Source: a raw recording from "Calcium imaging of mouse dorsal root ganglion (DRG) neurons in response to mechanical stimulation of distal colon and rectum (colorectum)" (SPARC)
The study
The authors record calcium signals in mouse dorsal root ganglia (DRGs, T12 to S1) kept ex vivo and still connected to the colorectum. They apply distension, mucosal shear and chemicals to the colorectum to characterise the sensitivity of its afferents and map where their cell bodies lie.

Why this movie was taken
It is one recording of many, covering different ganglia, focal layers and stimuli. This is the L1 DRG of a male mouse, 9.4 weeks, saline group; the file name indicates mucosal shear (fluid flow along the lining; 20-30 ml/min in the record). VGLUT2 sensory neurons express GCaMP6f (brighter when calcium rises); only a small share serve the colon. Widefield. Top: fluorescence as deposited, reduced in size. Bottom: same field, aligned, each spot's rise over its baseline relative to its surroundings (black none, white 4%), lightly smoothed; field-wide changes are hidden, and movement, focus shifts, debris or dust can light it up. 175 frames, 0 to 34.8 s, one kept in 20 of 3500, so brief events can be missed. Stimulus onset and scale are not recorded; the record's pixel size and frame rate don't fit this file.

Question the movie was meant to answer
Do any neurons in this ganglion change their calcium signal during colorectal mucosal shear, and if so, where and when?

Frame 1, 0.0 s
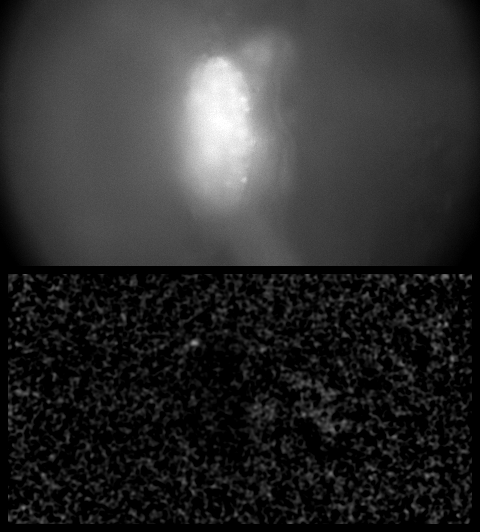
The oval, brightly fluorescent body is the L1 ganglion, packed with VGLUT2-lineage sensory neurons whose GCaMP6f brightens when cytosolic calcium rises. A few rounded cell bodies stand out along one flank, while the rest merge into a glow because widefield light mixes many cell layers. The paler tissue beside it is probably nerve root and connective sheath. Each neuron has one axon that splits, one branch running to the periphery and the other to the spinal cord. In colonic afferents, fluid shear on the mucosa may open mechanically gated channels at the endings. From other work, spikes travelling to the ganglion can invade the soma and open voltage-gated calcium channels, so GCaMP should rise within a fraction of a second and decay more slowly. Only a small share of these neurons serve the colon, so any response should be sparse.

At this moment the ganglion looks mostly quiet: its interior shows no cell-sized rise. One small spot on the margin opposite the resolved somata is slightly above baseline; it could be a neuron with raised calcium or an edge shift. Faint patches beyond the ganglion lie where no somata are evident, so neuronal firing is an unlikely cause. Bright resting fluorescence alone reflects indicator and cell density, not activity.

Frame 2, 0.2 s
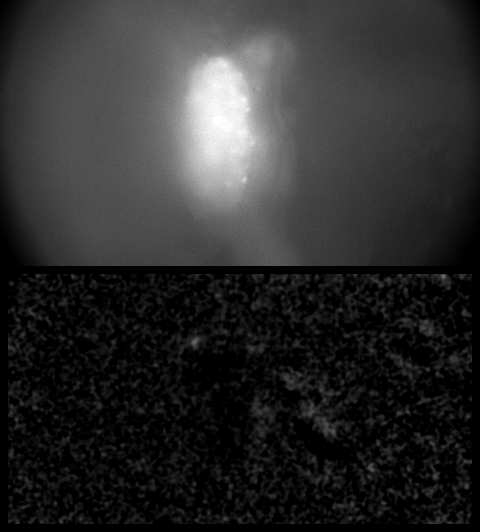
The ganglion's neurons show no new recruitment over this fifth of a second: no soma in the interior, and none of the rounded cell bodies along the resolved flank, shows a new calcium rise. GCaMP6f usually brightens within such a time once a soma fires a burst, so either shear has not begun, or it has not recruited L1 neurons in this focal layer strongly enough to be seen.

The small spot on the opposite margin is still there but dims by about a quarter, so it is more than single-frame noise. A neuron clearing calcium it had already taken up could do this, but so could a slight displacement of the steep ganglion edge; a renewed rise at the same place would help tell them apart.

Beyond the ganglion, the faint patches have become a little more coherent and lie beside a dark zone. That pairing suggests tissue or overlying material shifting slightly, perhaps with bath flow, rather than neurons firing.

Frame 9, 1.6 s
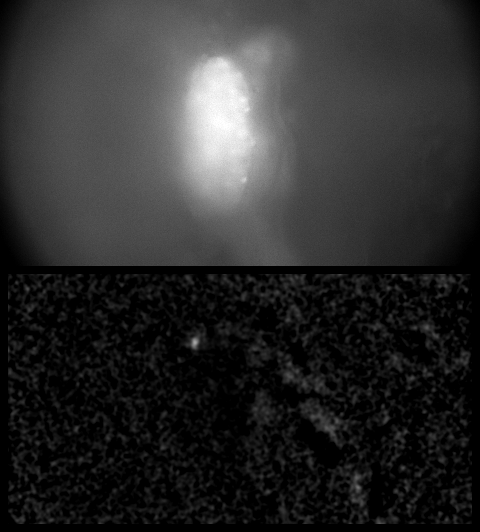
One cell-sized site at the ganglion margin, opposite the resolved somata, now behaves like a neuron raising its calcium. Its signal faded until about 0.6 s, then climbed to a peak at 1.4 s, about 1.9% above its surroundings and twice its level at 0.6 s, and is still near that peak at 1.6 s without moving. Decay followed by renewed brightening would fit a sensory neuron firing again, with spikes invading the soma and calcium entering faster than pumps and buffers clear it. Displacement is a poor explanation: the ganglion has not moved measurably, and a small shift or defocus of its resting image would change this site by only about half a percent. The compact rise is also present in the raw fluorescence, although no soma is resolved there at rest. Without a stimulus time, spontaneous firing is as possible as a shear response.

The remaining neurons in focus show no comparable rise. Outside the ganglion, broad patches paired with dark zones persist and another such pair has appeared farther out, consistent with drifting material or shifting tissue rather than firing.

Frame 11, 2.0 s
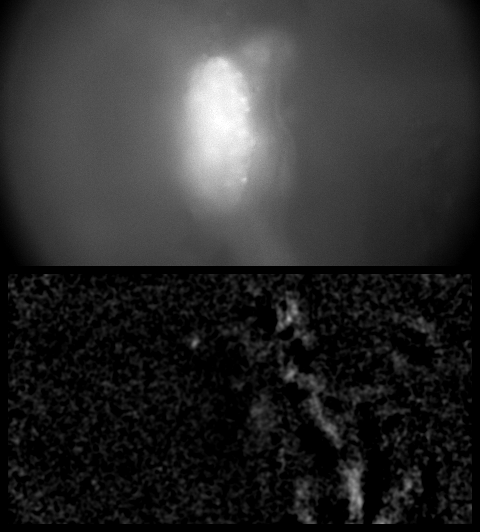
The candidate neuron at the ganglion margin is probably clearing calcium again: its signal falls from its 1.4 s peak to about two thirds of it by 2.0 s without shifting position. A fall over about 0.6 s fits pumps and buffers removing calcium after a short burst, with GCaMP6f following. This second fade suggests brief bouts rather than sustained firing. No other soma shows a clear rise, so nothing yet indicates broader recruitment by shear.

The larger change is mechanical. Bands along and beyond the outer border of the pale root or sheath tissue sharpen and strengthen from 1.8 s, each flanked by dark zones, and the edge of the tissue's outer tip starts drawing inward, toward the ganglion. Bath flow or a tug transmitted through the attached preparation could do this; whether it marks shear onset cannot be told. The marginal spot had already peaked before this movement began and fades while the bands strengthen, so the two do not simply share one movement.

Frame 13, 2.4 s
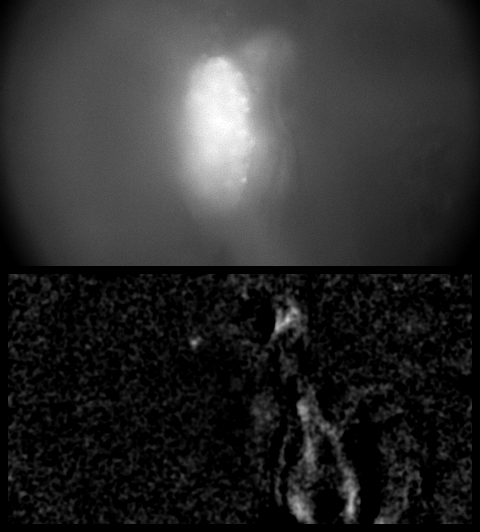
The root or sheath tissue beside the ganglion is being pulled or flexed toward the ganglion. At its outer tip, the tissue just inside the edge darkens while the rim beyond it brightens, because the bright lobe's edge has drawn inward by roughly half a soma's width. Farther along, separate bands have joined by 2.4 s into a long fork, with a thin line and dark gap running parallel to the sheath folds, and the folds themselves have shifted the same way by a smaller amount. Calcium in neighbouring somata would not follow tissue borders like this, so a tug on the attached nerve and sheath, perhaps driven by bath flow, is more likely; a focus change could contribute.

The candidate neuron at the opposite margin stops dimming and rebounds slightly by 2.4 s, to about three quarters of its peak. A few more spikes topping up its calcium would do this, but the ganglion itself is just starting to shift, so movement may contribute to this small step. A diffuse patch near the resolved somata is wider than one cell and does not grow, so it is not evidence of recruitment.

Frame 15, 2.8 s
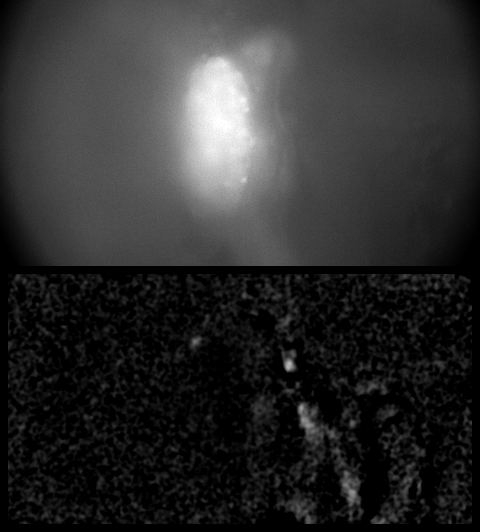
The root or sheath tissue reaches its greatest displacement toward the ganglion and then springs back, while no further sensory neuron joins in. The edge of the outer tip is farthest inward at 2.6 s and back near its starting position by 2.8 s, and its paired bright and dark zones shrink. The fork's inner limb and the thin line beside it also fade, mostly in the last 0.2 s. At 2.6 s the ganglion is carried the same way, by less than a tenth of a soma's width, and it recovers only in part. Separate regions reversing together suggest elastic recoil of a tugged or flow-flexed sheath.

A compact spot appears between the tip and the fork at 2.6 s and strengthens by 2.8 s. Its size could suit a soma, but it sits along the sheath, where none is resolved, and dark zones flank it, so a shifting fold or particle is more likely than firing.

The candidate neuron at the opposite margin holds its small rebound through 2.6 s and falls again by 2.8 s. That could be one more brief bout of firing, but the rebound coincides with the ganglion's own shift, so it is weaker evidence for firing than the peak at 1.4 s.

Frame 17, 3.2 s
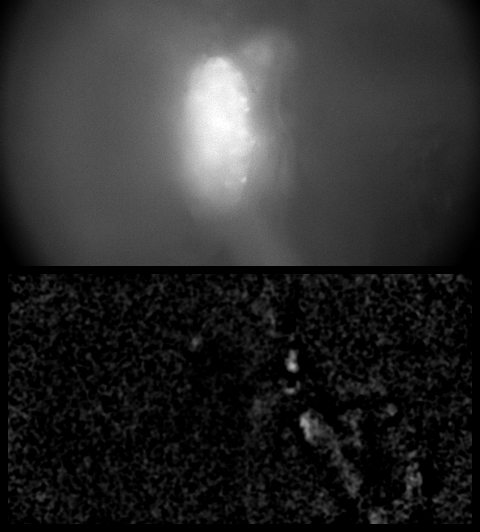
The root or sheath tissue keeps recoiling and, at its outer tip, now seems to have swung slightly past its starting position, while no additional sensory neuron raises its calcium. The tip's signal has reversed: by 3.2 s its outer edge is dark and the tissue just inside it is faintly raised, the opposite of 2.4 s. The edge was first drawn inward, toward the ganglion, and now lies slightly outward, as the rebound from a flow pulse or a tug on the attached nerve might cause. The inner limb of the fork has gone and the remaining band weakens at its far end, though other patches beyond the sheath change in different ways, so material may also be drifting there.

The compact spot along the sheath persists as two lobes, with a crescent sharpening across a dark gap. This pattern favours a shifting fold or particle over a soma filling with calcium.

The candidate neuron at the opposite margin loses about a quarter of its signal between 2.8 and 3.2 s. A steady fall is what calcium clearance should look like, although the ganglion has not fully returned to its earlier position and that could add to the remaining signal.

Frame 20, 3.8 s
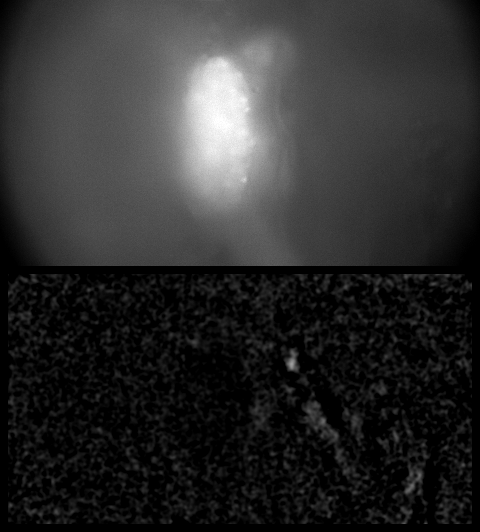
The candidate neuron at the ganglion margin is still clearing calcium: its signal drops by about a fifth between 3.2 and 3.4 s, then holds to 3.8 s at roughly a third of its 1.4 s peak, faint but above the flicker. If this is a soma, it has probably stopped firing in bouts, leaving pumps and buffers to remove what remains. The sheath signals are fading over the same interval, so a small local movement settling along with them could account for part of this tail. No other neuron takes over, and the diffuse patch beside the resolved somata stays faint, so there is still no sign of recruitment by shear.

The root or sheath tissue is approaching its baseline position but has not fully settled. The tip's signal disappears by 3.8 s, the crescent fades mostly by 3.6 s, and the long band weakens and narrows while a dark stripe sharpens alongside it. This paired pattern still fits sliding tissue. The compact spot persists in place, only slightly dimmer, perhaps a fold or particle left displaced.

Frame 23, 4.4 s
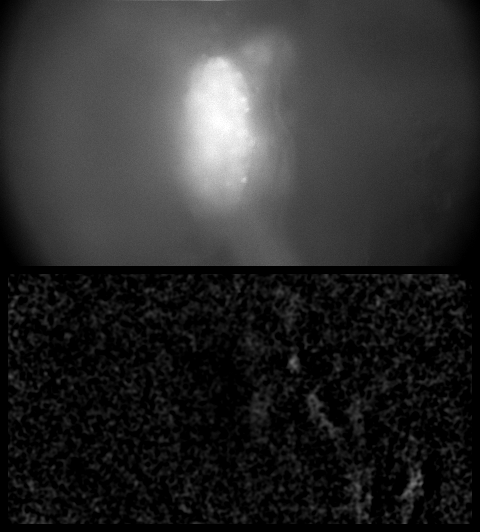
The L1 neurons show no new response in this focal layer. The candidate neuron at the ganglion margin keeps fading, to about a fifth of its peak by 4.2 s, and does not brighten again; its residue is now hard to see but has not quite reached baseline. Faint, diffuse patches lie along the flank with the resolved somata, including a new one toward the outer tip of the sheath by 4.2 to 4.4 s. They are wider than a cell and barely exceed background, so slight sheath movement or out-of-focus light explains them better than recruited neurons.

The sheath and the material beyond it are still settling, but not as one piece. The long band thins and shortens as its dark gap narrows, while a new patch appears beyond its far end by 4.2 s, suggesting that displacement is passing along loose tissue or that material is drifting. The compact spot holds until 4.2 s, then dims by 4.4 s, alongside the band. That shared decline supports a relaxing fold over a firing soma, though it does not prove it.

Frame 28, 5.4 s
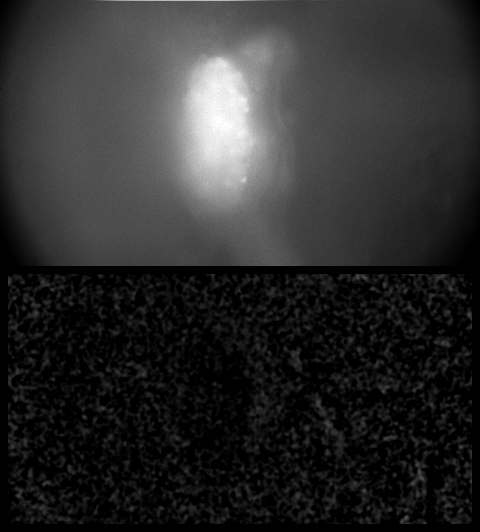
The sheath and the loose material beyond it have almost settled, and the L1 neurons in focus show no new rise. The long band first links with the patch beyond its far end, around 4.6 to 4.8 s. It then thins, and that far patch is nearly gone by 5.2 s. The faint patch near the sheath's outer tip fades over the same second, whereas the most distant patch weakens but keeps its dark partner. Loss of signal across separate places fits slack tissue easing back toward its resting position as a pull or flow disturbance dies away, though a slow return of focus would look similar.

The compact spot dims by 4.8 s, then persists as a faint streak roughly in line with the band. A soma clearing calcium should fade without changing shape, so this further favours a fold or fibre of the sheath.

The candidate neuron does not fire again visibly, and its residue sinks toward the flicker by 5.4 s. Since 2.6 s its decline has followed a roughly exponential course with a time constant near 1.3 s. That is plausible for calcium leaving a soma: with the slower GCaMP6s, proprioceptor and touch neurons in the DRG decay over about 2.6 s (PMC6709205). The haze beside the resolved somata only weakens.

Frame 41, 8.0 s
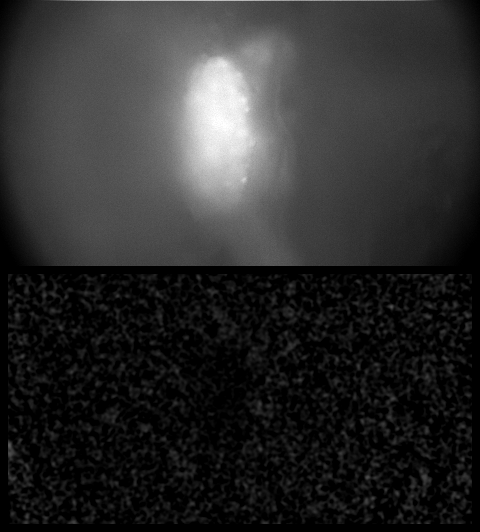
The L1 neurons in this focal layer stay at baseline, now with the neighbouring sheath almost still. The sheath's long band and the streak left by the compact spot are lost in the background by 5.8 s and do not clearly return. Their vanishing together supports a single slack fold settling over a soma clearing calcium. The candidate neuron's residue reaches baseline at about 5.6 s and the site then stays silent.

The patch farthest from the ganglion behaves differently: it keeps its dark partner until about 6.8 to 7.2 s, then weakens to a trace by 8.0 s. It outlasts the sheath's signals by over a second, so it is probably separate loose material or a surface settling at its own pace.

The haze beside the resolved somata is a little stronger around 5.8 to 6.2 s and weak again by 8.0 s, without condensing into a cell. A sustained or strong response here should now stand out, though brief firing, deeper neurons or shear not yet begun remain possible.

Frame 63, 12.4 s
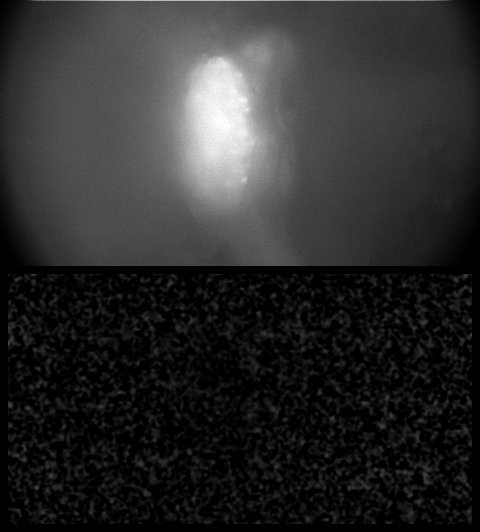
The L1 neurons in focus stay at baseline for these four seconds, and the preparation is close to mechanical rest. No cell-sized rise appears in the ganglion, along the flank with the resolved somata, or at the candidate neuron's site. The haze beside the resolved somata is faintly present around 10.2 to 11.0 s and barely discernible by 12.4 s, too weak and diffuse to count as firing. The last trace of the patch farthest from the ganglion is lost after about 8.8 s, while the ganglion itself creeps back over the last few hundredths of a soma's width left from the early tug.

This calm stretch is a useful control: with so little tissue movement, the map shows little beyond flicker, so the earlier bands were probably mechanical. Flicker is even lower over the bright ganglion, which should help reveal a soma's rise, although glow from neighbouring layers would dilute it. Either shear is absent, or it is not driving detectable calcium entry in these somata; a steadily firing neuron might also be hidden in its own baseline.

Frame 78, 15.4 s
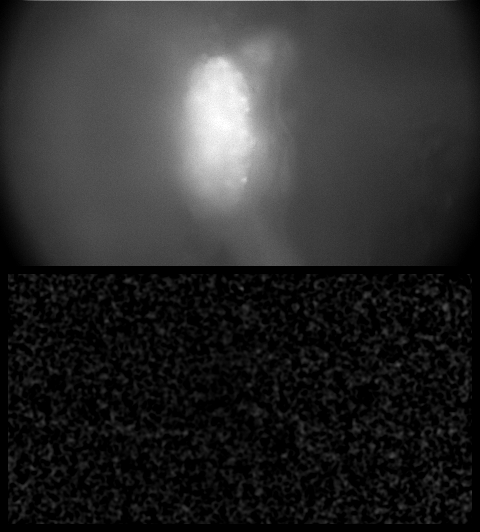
The L1 neurons in focus remain at baseline for another three seconds, and neither the ganglion nor its sheath moves detectably. No soma rises above flicker in the interior, along the resolved flank or at the candidate neuron's site, and the faint specks elsewhere do not persist from one moment to the next.

The candidate neuron has now been silent for nearly ten seconds. If its early signal was firing, as its rise before the tissue moved suggests, it was not a regular rhythm with bouts every second or so. If shear is already flowing, it is not evoking a detectable sustained response in this layer, but the lack of stimulus timing means this may simply be unstimulated rest.

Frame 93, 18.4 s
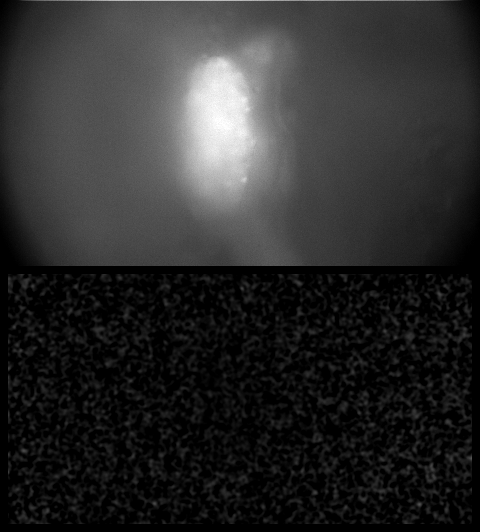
The L1 neurons in this focal layer stay at baseline for another three seconds, with the ganglion and its sheath still mechanically quiet. No soma rises above flicker in the interior or along the resolved flank, and the candidate neuron's site stays silent.

The quiet limits which responses could be happening. A slowly adapting afferent that began firing under steady flow should keep bringing calcium into its soma and build a lasting signal, and none is seen here. A rapidly adapting afferent might fire only when flow starts or stops, and one or two spikes could raise calcium too little or too briefly to be caught at this sampling. In other work, only some colonic afferents respond to mucosal shear, so a layer holding no responders would be unsurprising. Without a stimulus time, unstimulated rest fits just as well.

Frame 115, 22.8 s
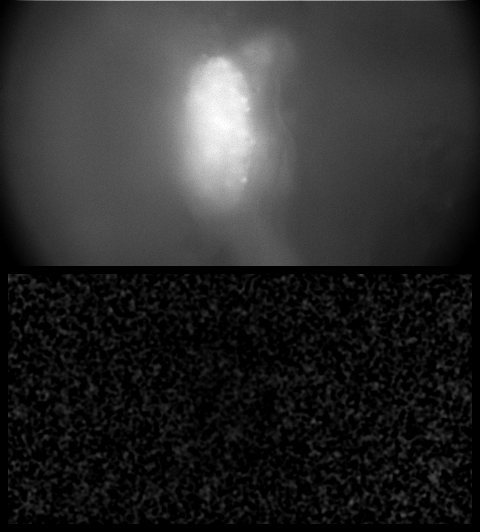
The L1 neurons in this focal layer stay at baseline for another 4.4 s, and the sheath and loose tissue around them remain mechanically settled. No soma in the ganglion, along the resolved flank or at the candidate neuron's site rises in a way that lasts from one moment to the next. Slightly denser specks far out beyond the sheath are no stronger than the surrounding flicker and lie where no somata are seen.

The raw glow of the ganglion does not brighten either; it dims by a few tenths of a percent, part of a slow decline that is probably bleaching. That argues against a large synchronous calcium rise, which the local map could hide, but a small shared change would be lost in the decline. This quiet still cannot separate unstimulated rest from shear that fails to recruit neurons in this layer.

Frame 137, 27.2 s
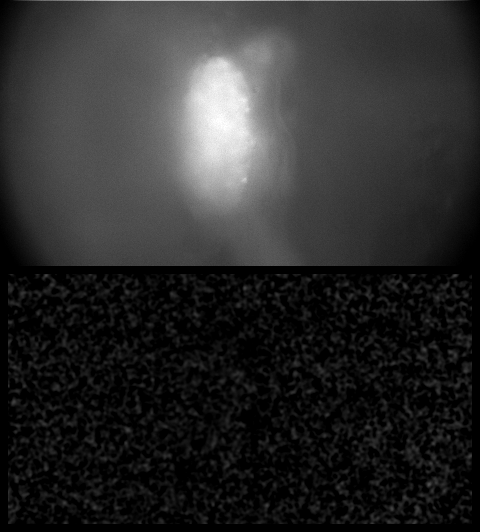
The L1 neurons in this focal layer stay at baseline for another 4.4 s, and the sheath and loose tissue stay settled. No soma in the ganglion interior, along the resolved flank or at the candidate neuron's site shows a rise that persists. Faint smudges within the ganglion around 26.4 to 27.2 s are no stronger than the flicker elsewhere and do not hold one cell-sized shape. Some flank somata look less distinct in the raw fluorescence at 27.2 s, but with no paired signal along the ganglion edge, this is probably a slight focus or contrast difference rather than calcium leaving those cells.

The candidate neuron has now been silent for over twenty seconds, so its activity was confined to the start of the recording. It peaked just before the sheath moved, so a neuron firing spontaneously, or still answering something that began before the recording, fits better than one excited by that tug; no stimulus timing is available to choose between them.

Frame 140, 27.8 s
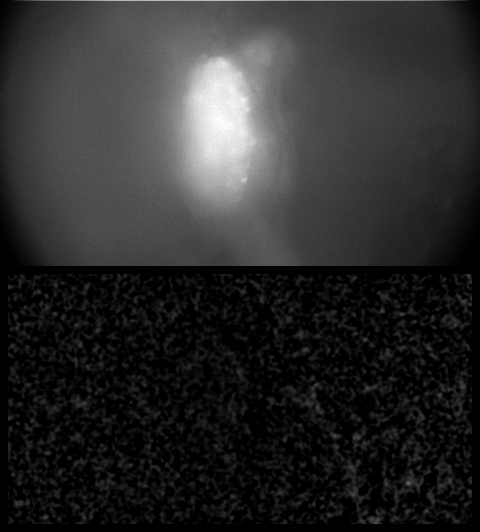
The sheath and the loose material beyond it are moving again after about 18 s of calm, while the L1 neurons in focus stay at baseline. By 27.4 s a faint dark zone marks the sheath's outer tip. At 27.6 s it is clearest, with a weak rise just inside, the same pairing as at 3.2 s, because the edge has swung outward, away from the ganglion, by roughly a fifth of a soma's width. It is nearly gone by 27.8 s. Far from the ganglion, a dark gap beside new patches gives way to a faint rise in about the same place between 27.6 and 27.8 s. Such a quick reversal fits a back-and-forth tug or flow pulse better than calcium, which would have to rise where no somata are seen.

No soma rises in a lasting way, and the candidate neuron stays silent, so this weak disturbance has not repeated its early signal. The flank somata look distinct again, supporting a passing focus change. The movement could accompany a change in flow, but cannot be taken as shear onset.

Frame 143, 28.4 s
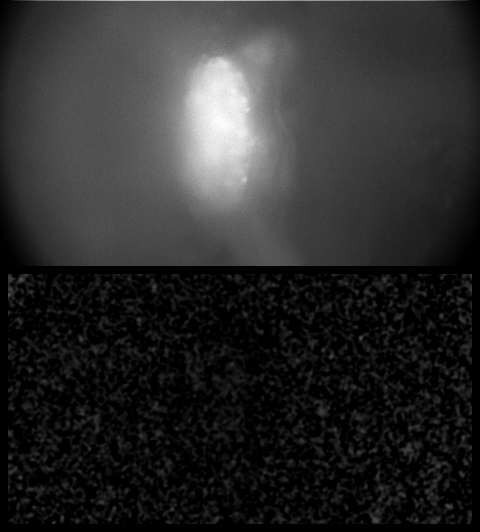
The sheath completes a brief back-and-forth movement while the L1 neurons in focus stay at baseline. At 28.0 s the sheath's outer tip is faintly raised where it was dark at 27.6 s, because its edge has swung back past rest toward the ganglion, by about a fifth of a soma's width. At the same moment a thin oblique line, already hinted at 27.8 s and about as long as the ganglion, sharpens beyond the sheath. Both weaken by 28.2 s and are almost lost by 28.4 s, when only faint patches remain in the loose material farther out.

Calcium in a nerve bundle could also make a line, but its link with the tip's reversal favours a fold or tissue edge shifting. The whole swing lasts about a second, and it is smaller than the early one, suggesting a weaker, shorter tug or flow pulse.

No soma in the interior or along the resolved flank rises above flicker, and the candidate neuron stays silent. This disturbance therefore evoked no detectable firing in this layer, though its relation to shear is unknown.

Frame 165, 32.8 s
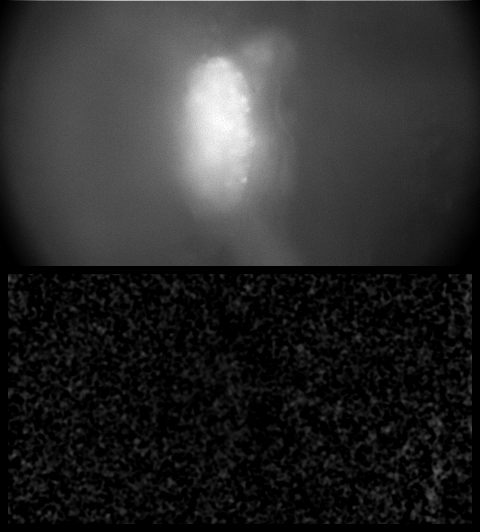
The L1 neurons in this focal layer stay at baseline for another 4.4 s, while loose material far beyond the sheath remains slightly displaced. A weak streak there emerges from faint patches by 29.2 s and is clearest around 29.8 to 30.6 s. It dims at 31.4 s, then appears longer and patchier at 32.0 to 32.8 s. The streak lies where no somata are seen and changes its outline over seconds, so slow creep or drift after the brief tug or flow pulse is more likely than calcium in neurons.

The ganglion's interior shows only a diffuse haze, at 29.2 and 32.0 s, that comes and goes without forming a cell. The candidate neuron stays silent: a faint flicker at its site near 30.4 s is no larger than chance flicker at other places in the ganglion. More than four seconds after the disturbance, no delayed or building response is visible, though weak firing or deeper responders could be missed.

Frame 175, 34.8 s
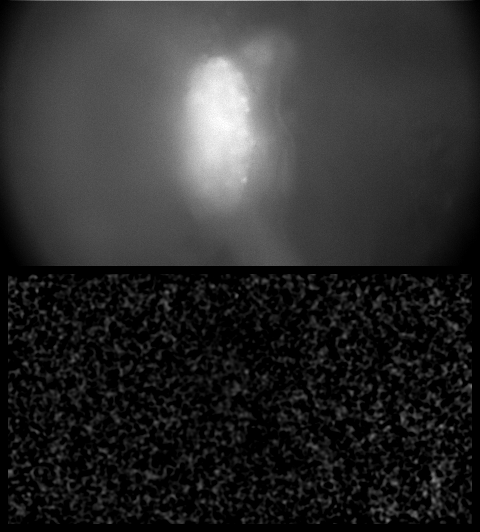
The L1 neurons in this focal layer end the recording at baseline, while loose material far beyond the sheath stays slightly displaced. Its streak is clearest around 33.2 to 33.4 s and persists, weaker, to 34.8 s, consistent with slow creep or drift. At 34.2 to 34.4 s a broad haze along the resolved flank, a dark gap beside it and a faint patch over the sheath appear together, then are lost by 34.8 s. That pairing suggests a slight shift or focus change rather than somata filling with calcium. Flicker is stronger in the last frame, so its isolated specks are not evidence of firing.

Overall, no neuron shows a response here that can be tied to shear. One site at the ganglion margin probably is a neuron: it was raised from the first moment, brightened again before the tissue moved, and faded to baseline by about 5.6 s without recurring. Without stimulus timing, the quiet of the others could mean non-responding neurons, unstimulated rest, or responses too brief, weak or deep to detect.

